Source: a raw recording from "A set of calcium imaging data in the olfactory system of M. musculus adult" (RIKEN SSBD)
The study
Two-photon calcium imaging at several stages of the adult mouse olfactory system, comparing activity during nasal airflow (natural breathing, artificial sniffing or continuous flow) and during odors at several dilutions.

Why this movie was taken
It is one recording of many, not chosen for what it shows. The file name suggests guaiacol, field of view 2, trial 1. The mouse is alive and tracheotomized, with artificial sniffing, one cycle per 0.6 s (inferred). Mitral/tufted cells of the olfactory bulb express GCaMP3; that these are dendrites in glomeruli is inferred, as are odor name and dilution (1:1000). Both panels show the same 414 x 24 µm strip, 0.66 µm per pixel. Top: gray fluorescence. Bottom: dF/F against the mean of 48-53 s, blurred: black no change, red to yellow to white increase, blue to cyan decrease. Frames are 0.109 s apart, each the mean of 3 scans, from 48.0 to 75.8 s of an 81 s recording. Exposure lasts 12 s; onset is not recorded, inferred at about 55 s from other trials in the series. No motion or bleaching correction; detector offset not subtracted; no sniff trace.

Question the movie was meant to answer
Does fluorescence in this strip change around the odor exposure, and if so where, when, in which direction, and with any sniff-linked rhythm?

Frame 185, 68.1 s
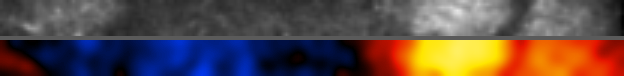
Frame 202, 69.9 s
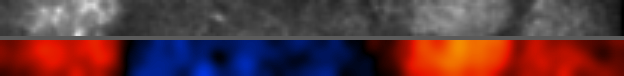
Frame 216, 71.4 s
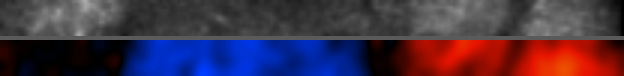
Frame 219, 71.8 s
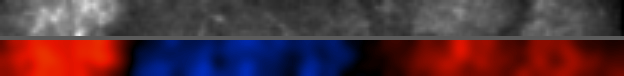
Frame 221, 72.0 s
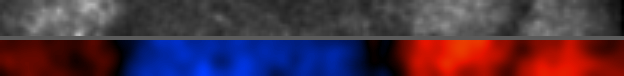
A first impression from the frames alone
Glomeruli that shared one airflow rhythm split after odor: one recovers, the other stays below rest. Seen: before odor, patch and neighbour pulse together; during odor they rise and pulse together, and both fall below baseline near 67.5-68 s. The patch is back above baseline by about 69.4 s, while the neighbour stays about 10-20% below to the last frame, with small in-step pulses. The step lies at a fixed border. Known: receptor adaptation and presynaptic inhibition of sensory axons can both outlast odor. Inference: the aftereffect may be specific to receptor type, so odor history would change which glomeruli report airflow. The retained small pulses suggest that some airflow drive remains. The notes report smaller neighbour deficits in repeats (4-7%), so size is uncertain. Focus drift, or dilation of an overlying vessel, could also dim one stretch.

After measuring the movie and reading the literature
Odor leaves neighboring smell units pulsing differently
In one imaged field of a mouse's smell center, two adjacent regions pulsed alike with each artificial sniff before a 12-second odor, but in 4 of 4 recordings one then pulsed more strongly above its resting level while the other pulsed weakly below it.

The decisive controls are missing: no blank-air trial, odor sensor, flow trace or structural marker. The split itself is solid; its cause is not.

Before guaiacol, the bright patch and the long stretch beside it pulse at the sniff rate of about 1.67 per second, 11-15 degrees apart and with similar relative size. After odor they part in 4 of 4 trials of this one field. From 70 s on, 36 of 36 patch cycles lie above, and 36 of 36 neighbour cycles below, every pre-odor cycle of the same trial. The patch ends 25-37% above rest; the neighbour ends 23% below in the main movie and 7-13% below in the repeats.

The first reader understated the patch. It overshoots, and its sniff pulses become 1.7-1.8 times larger, while the neighbour's shrink to about half in the main movie and 0.55-0.74 in repeats. The neighbour's shrinkage is less uniform: 31 of 36 cycles fall outside the pre-odor range. The joint fall below rest holds only for the main movie; in repeats the patch leads.

Averaging, normalization and display cannot produce opposite changes that also appear in absolute levels, both halves of the strip and the color panel. Pure dimming of the neighbour would need a background of 28-40 display units, against darkest columns below 1. A small depth shift is not fully excluded in the main movie, where the neighbour's structure matches least (0.86-0.90), and may enlarge that deficit. The excerpt ends about 8 s after odor, so duration is unknown.

Lasting loss of sensory drive is the plainest guess for the neighbour. One result speaks against its simplest form: the deficit is largest in the trial with the weakest odor response. It also says nothing of the patch. Lingering guaiacol acting on a sensitive glomerulus could explain the patch, since non-monotonic glomeruli are common (PMC11908152), although the patch holds level while glomeruli on the right decay. Rebound is also open. Calling these pulses 'airflow' after odor is therefore an assumption.

The nearest paper I opened, PMC4585128, shows that 30 s of odor lowers later glomerular odor responses for minutes. Left as new is an opposite change of sniff-pulse size in two adjacent regions matched beforehand, in one field and probably one mouse. The archive has no paper text; the probable source, Iwata et al. 2017, and the odor-afterimage paper (PMC3761593) could not be read, and either may show this. I score it as a robust new case of a known kind.

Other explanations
(a) Lingering low-level guaiacol drives the patch. Not testable here: no odor sensor or blank. FOR: late patch pulses are near odor size (18.0 vs 20.4, main movie); two right-hand glomeruli stay active for seconds and R1 rises at offset; mitral/tufted glomeruli with non-monotonic dose responses are common (PMC11908152), so dip-then-rise is possible. AGAINST: patch holds level (slope -0.012 to +0.013 F0/s) while right glomeruli decay (-0.055 to -0.104 F0/s). Does not explain the neighbour. Relative phase cannot decide. About 0.4 for contributing to the patch half.

(b) Rebound or release from inhibition in the patch. FOR: dip then overshoot. AGAINST: no decay over 6 s; no direct test. About 0.3 for contributing.

(c) Focus shift or vessel dilation dims the neighbour. FOR: structure correlation 0.86-0.90 in the main movie; pre-odor structure also drifts across trials (trial 1 vs 5, 0.86). AGAINST: 4/4 repeats, sharp fixed border, no lateral shift, patch rises at the same time, pure dimming fails. A depth shift need not act as pure dimming, so it may enlarge trial 1. About 0.08 as main cause.

(d) Airflow or valve state differs after odor. FOR: no flow trace; blank trials missing. AGAINST: must act oppositely on two regions previously matched in pulse size. About 0.12.

(e) Neighbour pulses are blurred patch light. AGAINST: amplitude is roughly even over most of the neighbour, falling only toward its far edge; right glomeruli pulse with very different phase during and after odor. About 0.05.

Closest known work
Nearest opened: PMC4585128. After 30 s of odor, mitral/tufted GCaMP2 glomerular responses to that odor fall to about 70% at 1 min and recover by 6 min; attributed to reduced peripheral input. Same: odor history lowers glomerular output for long. Differs: tests odor responses, not sniff-driven pulses in air; no adjacent opposite change in the passages read. Left as new: opposite, lasting changes of sniff-pulse size in two adjacent regions matched before odor, seen in one field.

PMC3761593 (Patterson et al. 2013 PNAS; not openable; title seen): odor representations 'persist as an odor afterimage'. Possibly closer, unread.

PMC8059884 (opened): suppressed mitral/tufted calcium usually goes with reduced glutamate input; prolonged increases after offset. Differs: odors of 2-4 s; no before/after airflow comparison in passages read.

PMC5719977 (opened): adaptation to long background odors in mitral cells. Differs: cell bodies, odor on odor.

PMC3578271 (opened): OFF and inhibited juxtaglomerular cells. Differs: cell type, short odors.

PMC11908152 (opened): non-monotonic mitral/tufted glomeruli; supports rival (a).

PMC6397952 (opened): sensitivity to concentration change between sniffs. Differs: time scale.

PMC3610170 (opened): odor offset can give apparent responses when sniffing changes; a caution for rival (d).

PMC12506969 and PMC7378796, both opened: airflow or sniff-locked activity, no post-odor split in the passages read.

PMC8127944 (opened): plume responses, analysis leaves out offset. PMC6596515 (not openable). PMC7335155 (opened): no match for offset or rebound.

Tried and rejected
Global flow, laser or bleaching change acting equally: rejected, opposite signs at one time. Lateral motion: 0-1 px after 70 s. Duplicate frames, saturation: none of note. Pure dimming: would need an implausible background. Light spread from the patch: disfavoured. Sniff-frequency change: none. Processing: the 3-scan average gives about 5.5 samples per sniff both before and after, so it cannot create the change; absolute gray levels, both strip halves and the color panel agree. Excerpting hides any recovery after 75.8 s.

Results that went against my reading: neighbour pulse reduction beyond the pre-odor range in 31/36 cycles, not all; adaptation-by-response-size prediction came out reversed across trials; patch and neighbour do not fall together in repeats; relative phase narrows by about 8-10 degrees, so 'timing preserved' was dropped; relative phase did not separate residual odor from air-driven pulses. 'The deficit shrinks only because the pre-odor level falls' is mixed: pre-odor level falls (nB 55.7 to 47.6), but the late absolute level also rises (41.6 to 46.4).

